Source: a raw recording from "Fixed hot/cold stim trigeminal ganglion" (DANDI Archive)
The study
Larval zebrafish were imaged by two-photon microscopy while flowing water was warmed and cooled in a fixed sequence, to ask how neurons of the trigeminal ganglion (somatosensory neurons of the head) respond to heat and cold. The archive also names the lateral hypothalamus.

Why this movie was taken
It is one of several planes in fish 97 (6 days post fertilisation, nac -/-; Elavl3-H2B:GCaMP6s), plane index 4, each with its own run. H2B:GCaMP6s lies in neuronal nuclei and brightens as calcium rises. One grey panel, 0.434 µm per pixel (field about 167 µm), aimed at the trigeminal ganglion; neighbouring brain and ganglia may be included, and no structure is labelled. The 198 frames span 0-1073 s, each averaging 13 raw frames (5.4 s), so brief events are blurred. Contrast is fixed; motion and bleaching are uncorrected, and sideways or depth shifts can mimic activity. Water temperature: about 24 °C at 30 s, 19 at 79 s, 25 at 107 s, 30 at 163-176 s, 33 at 227 s, 32 until 309 s, 19 at 417 s, 18 at 499 s, 25 from 545 to 629 s, 31 from 662 to 733 s, 24 at 868 s, 18-19 from 926 to 972 s, 28 at 1024 s, 25 at 1053 s, 31 at the end.

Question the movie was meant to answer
Does nuclear calcium signal in this plane change with water temperature, and if so where and when?

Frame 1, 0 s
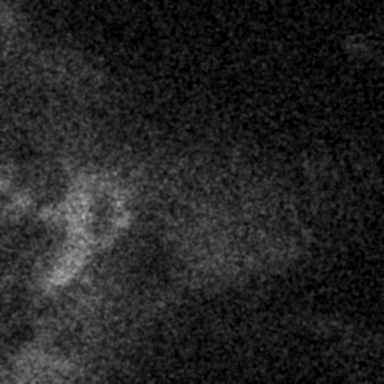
The trigeminal ganglion gathers the cell bodies of somatosensory neurons whose peripheral branches end in the skin of the head and whose central axons enter the hindbrain. In other work, larval zebrafish trigeminal neurons expressing the heat-gated channel TRPV1 respond increasingly at 28 °C and above (PMC4294643); cooling may excite others or simply release heat-driven ones. Channel opening depolarises the cell, firing lets calcium in through voltage-gated channels, and part of that rise reaches the nucleus, where H2B:GCaMP6s reports it and then decays with a time constant of about 4 s (PMC8154985). Warming and cooling the water will test which cells follow heat, cold or the change itself, and whether they adapt.

At the start, neural tissue shows only low, diffuse reporter signal. The strongest lies in a branching band that loops around a dim gap roughly 10 by 18 µm, larger than a typical neuronal nucleus, so the loop is more likely tissue around an unlabelled space than one cell. Beside it, a fainter patch some 60 µm wide could be a loose or slightly out-of-focus group of neurons, possibly the ganglion, but neither structure can be identified securely. Few nuclei stand out individually, and none is clearly active. Brightness here also reflects expression and depth, so this frame is only a baseline.

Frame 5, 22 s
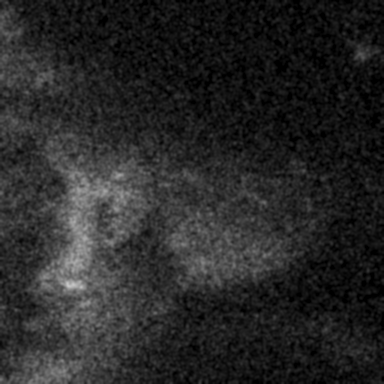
The tissue is probably settling through the focal plane, rather than neurons responding to temperature. The water stays near 24-25 °C, yet the field slides about 1 µm sideways within the first frames and the band, the neighbouring patch and the tissue below all brighten together. The branching band straightens, loses its side branch and closes in around the dim gap, while the neighbouring patch brightens along its lower side and gains a clearer border. Newly active nuclei could change the bright pattern, but they would not shift the whole field, so the larva is perhaps settling or tilting in its mount.

The patch now looks more like a compact cell group, which fits a ganglion slightly better, though its nuclei remain unresolved and its identity uncertain. Its broad, gradual brightening matches the shift and need not mean shared firing.

At the band's lower end, a spot about 10 by 4 µm strengthens from 11 s onward. It could be an active nucleus or two, but the band is reshaping right there, so cells moving into focus explain it equally well. No thermal response can be assigned yet.

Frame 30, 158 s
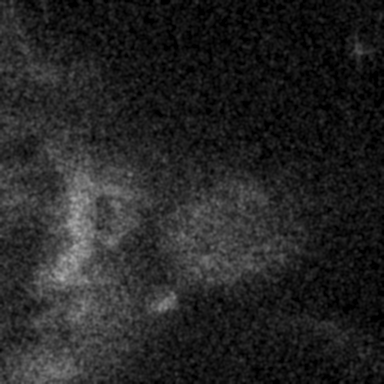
Cooling probably activates two sets of cells here, and a third set then fires together without a temperature step. As the water cools toward 19 °C, a nucleus-sized spot at the compact group's far end builds from 54 s, peaks at 76 s and fades by 114 s. A patch of cells above the loop rises from about 60 s, stays bright to 114 s, when the water is already back near 25 °C, and fades by 142 s; a neighbouring patch is brightest at 98-114 s. These staggered rises fit calcium building in different cold-sensitive neurons, with a lag from tissue cooling and the reporter. The band's side branch and lower end strengthen too and then recede, so some focal shift may add to this.

At 131 s, with the water near 24.5 °C, at least five nucleus-sized spots along and below the band flash to two to four times their earlier brightness. About a third of the rise remains one frame later and almost none by 142 s, the clearance expected of this nuclear reporter after a short burst. A swim or startle could be the cause, but nothing here records behaviour.

At 158 s, a spot about 11 by 7 µm appears between band and group, where none was visible before. It could be one or two heat-activated nuclei, or cells newly in focus.

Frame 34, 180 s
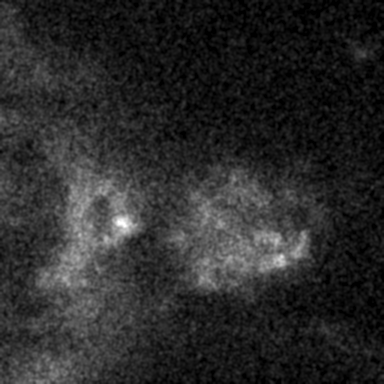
A cell on the loop's side facing the compact group is probably starting to respond to heat, the strongest candidate so far. Its nucleus-sized spot, about 9 by 7 µm, begins to brighten at 163 s, as the water reaches 30 °C, and rises in each frame to about four times its 158 s level by 180 s. The dim wall across the gap barely changes, so this steady build-up fits calcium accumulating in one or two nuclei as heat-gated neurons fire, better than a shift of the whole loop. In other work, TRPV1-expressing trigeminal neurons respond from about 28 °C (PMC4294643).

The compact group behaves differently. Through 174 s it stays dim and even; by 180 s, within one frame, its signal rises broadly and several nucleus-sized spots stand out along the lower edge farthest from the band. That abruptness suggests many cells firing together, perhaps as the larva moves, although a tilt bringing the group into focus could contribute to its new texture and sharper edge.

The 158 s spot persists at 163 s and is gone by 169 s although the water stays warm, so it was either a brief response or cells leaving focus.

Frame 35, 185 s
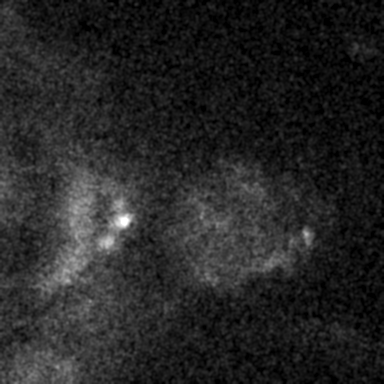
The compact group's rise at 180 s was probably a brief burst of firing with some movement added. Within one frame, still in warm water, less than half of the rise remains and most lower-edge spots fade or change shape. H2B:GCaMP6s in other work decays with a time constant of about 4 s (PMC8154985), so calcium from a short burst could clear this far in 5 s. The tissue also shifts: the band straightens into a slanting line, the gap lengthens, and the group's outline changes, so focus may account for part of the loss. A response that ends while the water stays warm does not simply follow temperature, and firing linked to a body movement is one possibility.

The spot on the loop's side facing the group stays fully bright through this shift, having built up since 163 s, so its cell remains the better heat candidate. A second nucleus-sized spot now stands out about 11 µm farther down the same side; it had been rising more weakly since 169 s, as a neighbour with a higher threshold would. At the group's far end, one small spot also persists, though reshaped.

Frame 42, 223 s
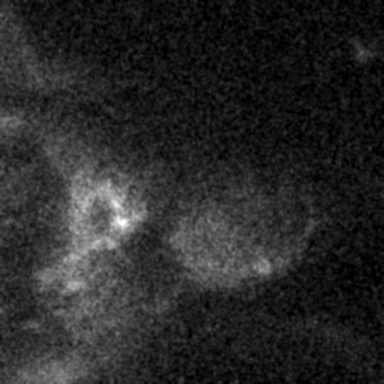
The cell on the loop's side facing the compact group follows the water temperature closely enough to support a heat response. Its signal dips by about a sixth at 196-202 s, as the water falls back to 28.6 °C, and recovers by 218 s as it warms past 32 °C. The spot stays in place throughout, so a strongly expressing nucleus merely brought into view would not explain the dip as simply.

Its neighbours are also above their cooler baseline. The second spot, farther down the same side, drops after 185 s but holds a partly raised signal, while an upper one on that side dips near 202 s and strengthens at 212-223 s. Together they suggest heat-sensitive cells with different thresholds, the last ones recruited as the water approaches 33 °C.

The compact group may contain a similar cell: a lower-edge spot fades at 202-207 s and returns by 212 s, tracking the same dip. The far-end spot, by contrast, is gone by 191 s.

The tissue is still moving a little. The loop forms a fuller ring around its gap, and by 223 s the group dims along its upper side while its lower side sharpens, which could be focus, recruited cells or both.

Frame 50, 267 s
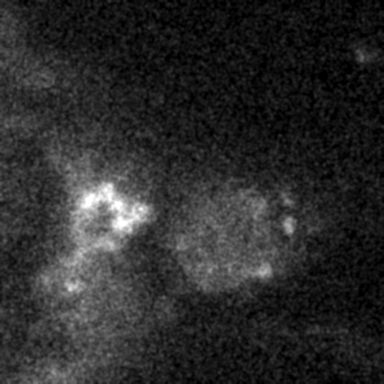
Heat now recruits a growing set of cells around the loop. On the side facing the compact group, two nucleus-sized spots about 8 µm apart brighten from 223 to 245 s; the upper one climbs most, catching up with the cell that responded first, while the loop's gap and opposite wall keep similar positions. This build-up fits calcium accumulating in nuclei during continued firing. The first cell now reaches the display's limit, so further growth or adaptation in it cannot be judged.

From 245-251 s, with the water held near 32-33 °C, the loop's upper wall brightens and a projection toward the group strengthens. Cells with higher thresholds, or inputs that build slowly, would join in this order. A shift of the tissue could also redraw the outline, but it would have to leave the first two spots in place.

In the group, the lower-edge spots flare at 240 s and then ease while staying above their cooler level, consistent with a sustained heat response carrying a brief burst. At its far end, a spot about 5 by 8 µm appears over 256-267 s; it could be one cell beginning to fire or a nucleus entering focus.

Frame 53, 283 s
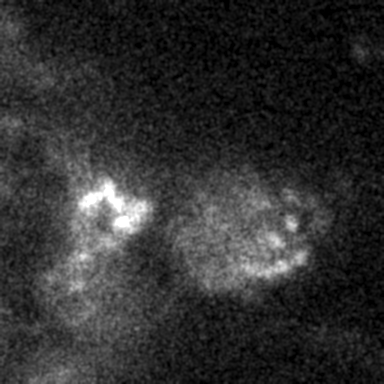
Cells in the compact group probably fire a brief burst here, with a slight shift of the group added. With the water still near 32 °C, the group dims slightly and its far-end spot weakens through 278 s. Then, by 283 s, that spot returns, a nucleus-sized spot appears nearby inside the group, and a beaded arc about 30 µm long stands out along the lower edge. Such a rise within one frame fits calcium entering several nuclei together, and the loop beside the group keeps its outline, so the whole field has not moved. The group also extends farther beyond its far end, so it may have tilted or outlying cells may have joined in. The pattern resembles the brief 180 s flare and has no new temperature step to trigger it; a burst accompanying a body movement is possible. How quickly it fades will help test this.

Around the loop, the lower spot facing the group, the upper wall and the projection all stay bright, as sustained firing of heat-sensitive neurons would keep them. Their signal is near the display's limit, so adaptation in the brightest cell could be hidden.

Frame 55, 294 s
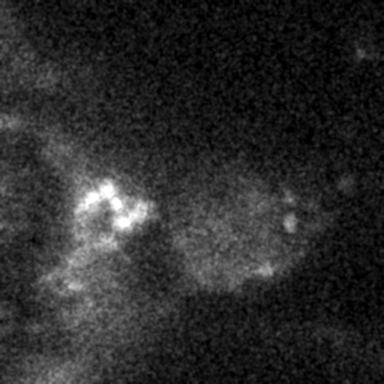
The compact group's 283 s flare fades as calcium from a short burst would. About a third of the rise remains by 289 s and almost none by 294 s, close to the decay reported for nuclear GCaMP6s (about 4 s; PMC8154985). By 289 s the inner spot is almost lost and the beaded arc has shrunk to one main spot with a faint tail; by 294 s the whole group is dimmer, and the remaining arc spot has weakened. The uneven fade could reflect cells that fired for different times, with a small return shift of the group contributing. A burst that ends in steady warm water is not a sustained heat response of the whole group, although the lower-edge spot stays above its cooler level.

The far-end spot, about 5 by 9 µm, holds through 289 s and then dims and lengthens, so its cell may fire longer than its neighbours, or may be leaving focus.

The lower spot on the loop's side facing the group stays bright as the loop's floor becomes clearer again. With the water still near 32 °C, its persistence is what a non-adapting heat-sensitive neuron would show.

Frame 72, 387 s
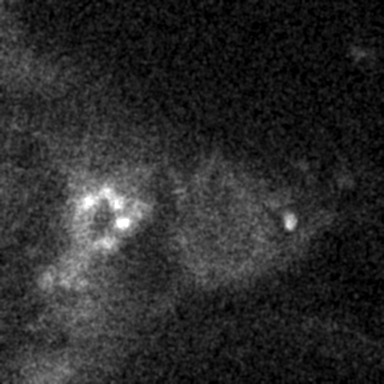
Heat-driven cells around the loop begin to drop out as the water cools from about 32 °C, and those recruited last leave first. The projection toward the group peaks near 338 s and then falls by about half by 387 s, and the upper wall dims with it, while the lower spot facing the group and its upper neighbour stay bright. Cells with different thresholds would leave in this order. The two persistent cells are still bright with the water near 23 °C, well below their onset temperature, so they outlast their stimulus through slow tissue cooling, prolonged firing, or display saturation hiding an early decline.

At the compact group's far end, one cell becomes the best candidate for a response to cooling. Its nucleus-sized spot is nearly lost at 310-338 s, builds from 343 s, is brightest near 370-376 s and remains bright at 387 s. It also brightened in the first cooling, and in another plane of this fish several nuclei on the group's upper and far sides light up in turn during the same fall. Because it appeared in warm water too, a nearby nucleus or a focal shift remains possible.

Near cooling onset, a lower-edge spot about 8 µm wide is bright at 310 s and fades by 354 s, fitting a heat response that ends.

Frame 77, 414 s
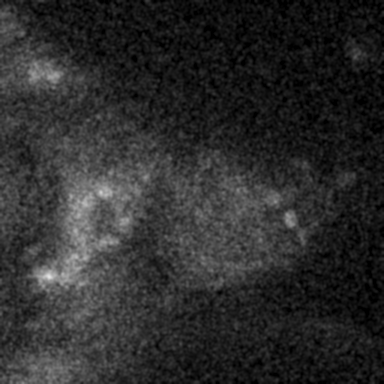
Heat-driven cells beside the loop switch off as the water nears 19 °C. The bright cell facing the compact group, its two neighbours and the upper wall all fall from 392 s; the first loses about three-quarters of its rise by 414 s, while the dim wall across the gap changes far less. A fall over four or five frames is slower than the reporter alone would clear, so firing probably dwindles across the set rather than stopping at once. It comes about a minute after the water passed below 28 °C, so either the tissue lags the water or these neurons keep firing. A focal shift may add to the shared dimming.

Cells favouring cold begin to replace them. A patch about 16 µm wide above the loop brightens from 398 s, and the cell or cells at the band's lower end strengthen from 398 to 414 s; both also brightened in the first cooling.

The far-end cell dims from about 398 s while cooling continues. It responded during the fall rather than at the lowest temperature, so it may be tuned to intermediate cool, adapt, or be leaving focus. By 409-414 s a nucleus-sized spot and a thin tail appear beside it.

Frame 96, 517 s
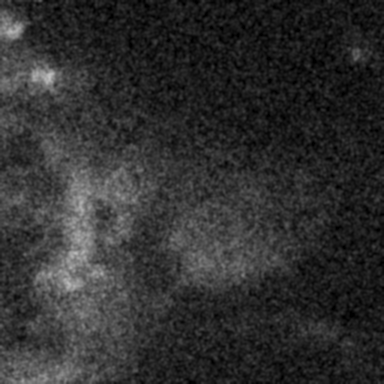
The cells in the patch above the loop keep their signal raised through the cold, the best evidence for sustained cold-driven firing. With the water near 18-19 °C, the patch rises until about 474 s and is still bright at 517 s, as rewarming begins, and a neighbouring patch strengthens too. In three other planes of this fish the same region also brightens in the cold while the tissue outline stays steady, so cold-sensitive neurons there are likely; a focal shift is no longer needed to explain them. Whether they belong to the trigeminal ganglion is unknown.

Other cells do not hold. The compact group's far-end spots are lost by 430 s, and the compact bright spot at the band's lower end weakens and later breaks into a broader patch. Adaptation or tuning to falling temperature would do this, with movement possible.

Inside the group's upper far side, a nucleus-sized spot strengthens from about 458 s, is brightest near 485 s and is gone by 501 s, in steady cold. This could be a late, transient cold response.

Around the loop, the former heat-driven cells are down to baseline, which leaves the loop looking like a straighter band. The group's upper side dims, leaving its lower part clearest.

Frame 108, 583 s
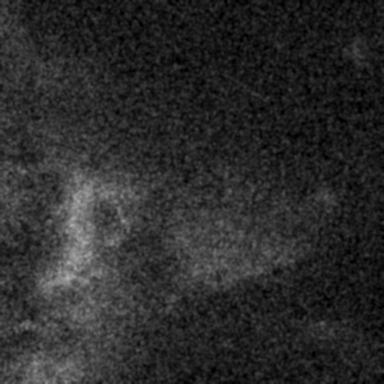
The cells in the patch above the loop lose their signal as the water rewarms from about 18 to 25 °C, as cold-driven neurons would once their stimulus ends. The patch is still clear at 539 s, faint by 550 s and nearly lost by 561 s, and its neighbour fades with it. The decline is slower than the reporter alone would clear, so firing probably dwindles with warming.

At 566 s, in steady water, a separate set of neurons fires together: at least six nucleus-sized spots flash along and below the band, most to two to four times their earlier brightness. Several lie within about 2 µm of those that flashed at 131 s, so the same cells are probably active again. Somewhat less than half of the rise remains at 572 s, when one spot below the band still stands out, and almost none at 577 s, as calcium from a short burst would clear. With no temperature step, a burst linked to a swim or startle is possible, but no behaviour is recorded. Chance passage through focus fits poorly, because the same nuclei return.

A small spot beyond the compact group's far end also appears at 566 s and lingers. The loop's far wall thins around a clearer gap, and no heat or cold response is evident by 583 s.

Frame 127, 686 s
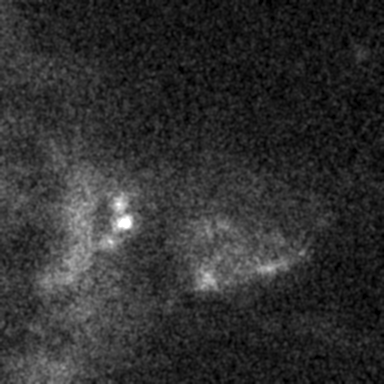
Cells on the loop's side facing the compact group respond to heat again, so this second warming is the strongest evidence so far. They stay dim with the water at 25 °C and still at 659 s. The cell that responded first in the earlier warming brightens again from 664 s, as the water reaches 31 °C, and is near full brightness by 675-686 s; a neighbour about 8 µm above and another about 11 µm below rise more slowly. Such a staged build-up at the same sites fits calcium accumulating as heat-sensitive neurons fire. Through 675 s the loop and gap keep much the same outline, so a focal shift is a poor explanation for the onset.

The group's lower edge joins in: a spot about 9 µm wide and a streak about 20 µm long, probably several nuclei, strengthen over the same period. The streak lies where the edge brightened in the first warming, and in another plane of this fish a lower-edge spot also brightens in both warm periods, so some group cells are probably heat-sensitive too. By 686 s the group's upper side has dimmed and its outline changes slightly, so a small movement accompanies the response.

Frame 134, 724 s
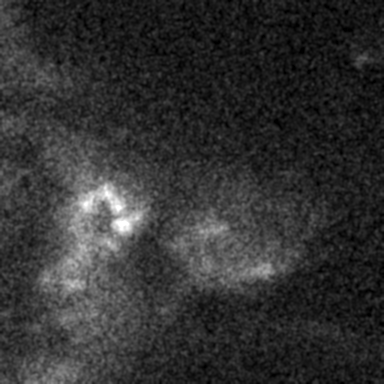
Several cells around the loop hold or gain signal while the water stays near 31 °C, as sustained firing of heat-sensitive neurons would produce. On the side facing the compact group, the first cell remains bright in every frame; the lower one is brightest near 692-703 s and then eases to a raised plateau, perhaps partly adapting; and the upper one reaches full brightness by 703-714 s.

From 703-708 s the loop's upper wall builds into an arch about 25 µm long, followed by a projection toward the group at 714-724 s. The same sites came on in the same order during the first warming, after the same first cell. A fixed order of recruitment fits neurons with different thresholds or delays; slow warming-linked movement could repeat as well, but the first cell keeps its place while the others join.

The tissue does shift briefly: at 692-697 s the band slants and the group shrinks to its lower part, much as at 185 s, and then largely returns. In the group, the lower-edge spot nearest the band is nearly lost by 697 s, while the streak stays raised through 724 s, so part of the edge shows a sustained heat response.

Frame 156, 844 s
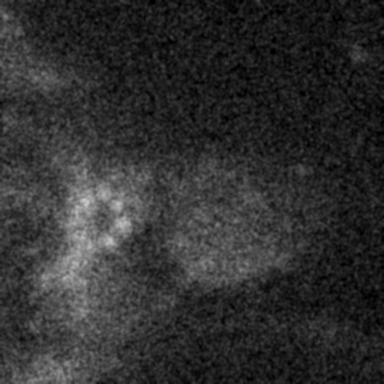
The cells around the loop lose their raised signal as the water cools from about 31 °C toward 24 °C, as heat-driven neurons would once their stimulus weakens. The loss is late and staged: the projection toward the group peaks near 763 s and recedes by 806 s, the arch dims by 822 s, and the persistent cell facing the group stays bright until then, falling to about half of its rise by 844 s. Cells recruited last again leave first, as in the first cooling, which fits graded thresholds. The persistent cell's half-fall comes about 58 s after the water passed below 28 °C, the same delay as before, although the water is now some 5 °C warmer at that moment. A delay set by the neurons or by slow heat loss from tissue therefore fits better than one fixed switch-off temperature. At 844 s the loop is a ring of dim, nucleus-sized spots around the same gap.

A nucleus-sized spot below the band is also brightest in the late warmth, from about 735 to 784 s, and fades by 822 s; a second heat-linked site is possible.

The compact group's lower-edge streak eases by 784 s, while its upper side fills out by 822 s, as in earlier coolings. Cool-driven cells or a small focal shift could explain that filling.

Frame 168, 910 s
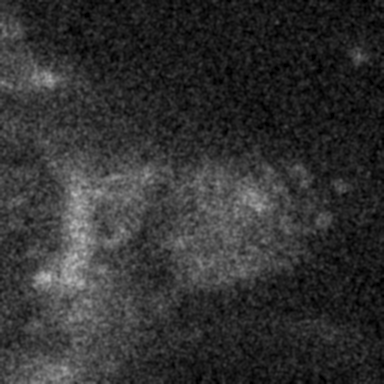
Cells in the patch above the loop raise their signal again as the water cools from about 24 °C toward 19 °C, the third repeat expected of cold-driven neurons. The patch is weak through 882 s, compact and brighter by 888 s, and still rising at 910 s. The band's lower-end spot strengthens with it by 893-910 s, as it did in both earlier coolings, so cells there may respond to cooling too.

Inside the compact group's upper far side, a nucleus-sized spot appears by 866 s and broadens to about 11 µm by 910 s. It lies near the brief spot seen in the first cold hold, so one or two cold-sensitive cells are likely there. At 910 s, several separate spots 6-7 µm wide emerge around the far end together; in another plane of this fish similar far-end nuclei brighten during cooling, so these may be active cells, though entry into focus is possible.

The loop's side facing the group keeps fading smoothly to baseline by about 899 s, as the last heat-driven firing would run down. Losing those bright nuclei leaves the loop looking like a straight band with a side branch, so this change of outline need not mean a new depth.

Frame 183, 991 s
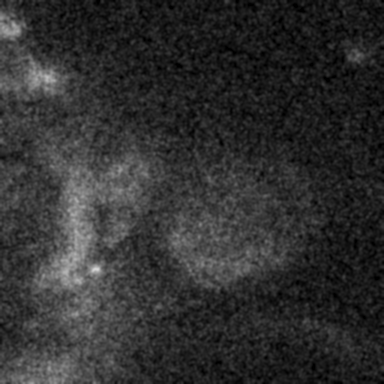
Cold-driven cells separate into sustained and transient kinds. In the patch above the loop, signal keeps rising to about 959 s with the water near 18-19 °C, then eases but stays raised at 991 s as rewarming begins; a neighbouring patch rises later, from about 942 s. This repeats the first cold hold and fits sustained firing, with the neighbour slower or less sensitive.

In the compact group's upper far side, one or two cells peak at 915 s, near the end of the cooling, weaken from 931 s and are lost by 964 s while the water stays cold. Adaptation, or a response to falling rather than low temperature, would do this. The small far-end nuclei vanish and the group's whole upper side dims too, leaving its lower edge clearest, so some drift out of focus is possible. The cell here peaked earlier than in the first hold, so its timing is not fixed.

The band's lower-end cell likewise peaks at 915-931 s, brightens again near 964 s and is lost by 991 s.

At 980-991 s a spot about 5 µm wide brightens beside the band's lower end. It may be a nucleus responding to warming or newly in view.

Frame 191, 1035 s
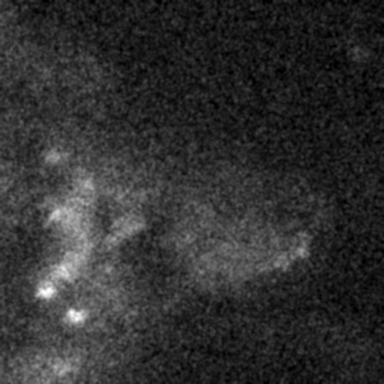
Cells in the patch above the loop lose their signal as the water warms from about 19 toward 28 °C, as at both earlier rewarmings. The patch weakens by 997 s, is faint by 1008-1013 s and nearly gone by 1019 s; its neighbour holds slightly longer and drops at 1008-1013 s. This gradual loss fits cold-driven firing that stops on warming.

The small spot beside the band's lower end fades by 997 s and is lost by 1008 s as warming continues, which argues against my 991 s suggestion of a warming response unless it was very brief.

At 1035 s the set of neurons that flashed at 131 and 566 s fires again. Two spots about 9 µm wide flare at and below the band's lower end, others brighten along the band, and each main spot lies within about 2 µm of its earlier site. The band seems to bend and split because these nuclei stand out along it. The loop's side facing the group gains an 18 µm streak, and the group's far lower edge brightens in the same frame. Such shared, repeated firing suggests a common event, perhaps a swim or startle that also moves the tissue slightly. The water is just past its 28 °C peak, so no fresh warming step explains it, and the heat cells beside the loop do not respond to this brief 28 °C peak.

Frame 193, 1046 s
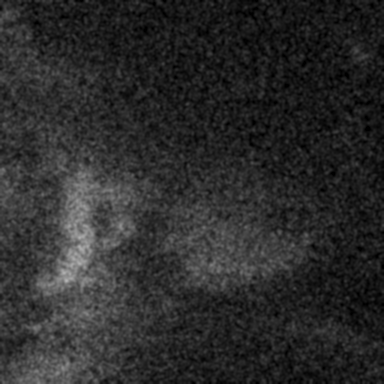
The neurons that fired together at 1035 s fall silent at once, and their nuclear calcium signal clears. By 1040 s the two bright spots at and below the band's lower end have almost gone, along with a small one above the band; under a fifth of the rise remains. Nuclear GCaMP6s decays with a time constant of about 4 s in other work (PMC8154985), so a short burst within the previous frame could clear this far, and cells leaving focus are not required. The loss is somewhat faster than after the 131 and 566 s flashes, so a brief movement may have contributed. The band loses its apparent bend and split as the bright nuclei along it fade.

On the loop's side facing the compact group, the streak breaks into two faint spots at 1040 s and a soft patch by 1046 s, as the gap becomes better enclosed. The group's far lower edge fades in two steps, leaving the group dim and even. With the water cooling from 28 toward 25 °C, no cell shows a distinct thermal response.

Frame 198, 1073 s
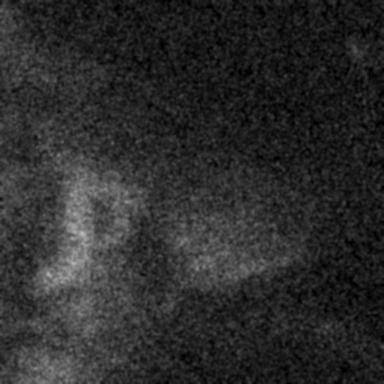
Neurons show no clear heat response by the end, but the warming has barely lasted long enough to test them. The water passes 28 °C only at about 1065 s and reaches 31 °C in the last frame; in the two earlier warmings the best heat cell took 20-27 s after passing 28 °C to reach half of its rise. On the loop's side facing the compact group, the soft patch fades by 1057 s, a faint streak shows at 1062 s, and by 1073 s the whole wall forms a fuller, even ring around the gap. This absence therefore does not weaken the earlier heat responses.

The group's lower edge sharpens from 1062 s into a nearly straight line about 28 µm long by 1073 s, but its nuclei do not brighten distinctly, so a small change of focus is as likely as the start of a response.

Across the recording, cells around the loop, and some along the group's lower edge, behave as heat-sensitive neurons, and the patch above the loop as cold-sensitive ones. Repetition at fixed sites makes calcium responses likely; small movements, and the unlabelled anatomy, leave the identity of each cell open.

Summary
Trigeminal neurons sense skin temperature; in other work, larval zebrafish neurons expressing TRPV1 respond from about 28 °C (PMC4294643), and H2B:GCaMP6s reports the resulting calcium in nuclei. Here, several nuclei around the loop, beside a compact cell group that may be the ganglion, brightened in both long warm periods. One led, rising from 163 s and again from 664 s; neighbours, an upper arch and a projection joined in the same order each time, and the last to join were the first to fade. Part of the group's lower edge also followed heat. Cells in a patch above the loop did the opposite, rising in all three coolings (about 60, 398 and 888 s) and fading on each rewarming (by 142, 561 and 1019 s). Single cells in the group's upper and far side brightened only transiently during cooling. At 131, 566 and 1035 s, with no matching temperature step, the same set of nuclei along and below the band flashed for a frame or two; the group flared similarly at 180 and 283 s. Small tissue movements accompanied some of these changes.

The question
Yes, nuclear signal in this plane very probably changes with water temperature, at repeatable places. Loop cells were bright from about 174 to 398 s and 670 to 833 s, and the leading one dipped when the water briefly fell to 28.6 °C near 196 s. The patch above the loop was bright at 71-114, 414-539 and 910-991 s, and the same region brightened with cold in three other planes of this fish. Movement cannot be excluded for every spot, but does not readily explain fixed positions, repeated order and brightening at one site beside an almost unchanged wall. The last warming ended too soon to test the heat cells. Whether each responding cell lies in the trigeminal ganglion is not shown.

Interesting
1. The leading heat cell outlasts its stimulus: its signal halves about 58 s after the water passes below 28 °C in both coolings, with the water then near 20 °C and 25 °C. The reporter clears in seconds, so slow tissue cooling or prolonged firing is likelier. Confidence in the delay is moderate, in its cause low. A temperature probe beside the head, with heat steps of different lengths, would separate these.

2. Heat cells ring a dim gap of about 10 by 18 µm and join in a fixed order, last in, first out, as if thresholds were graded. Confidence in the order is moderate, in the thresholds low, because the display limit hides the brightest signals. Slow ramps, with vessel, axon and trigeminal markers, would test both threshold and identity.

3. The same nuclei flash together at 131, 566 and 1035 s and lose at least half of the rise within 5 s. Confidence that they fire together is fairly high; a link to swims or startles is a guess. Recording the tail during imaging, and repeating with paralysed larvae, would test it.

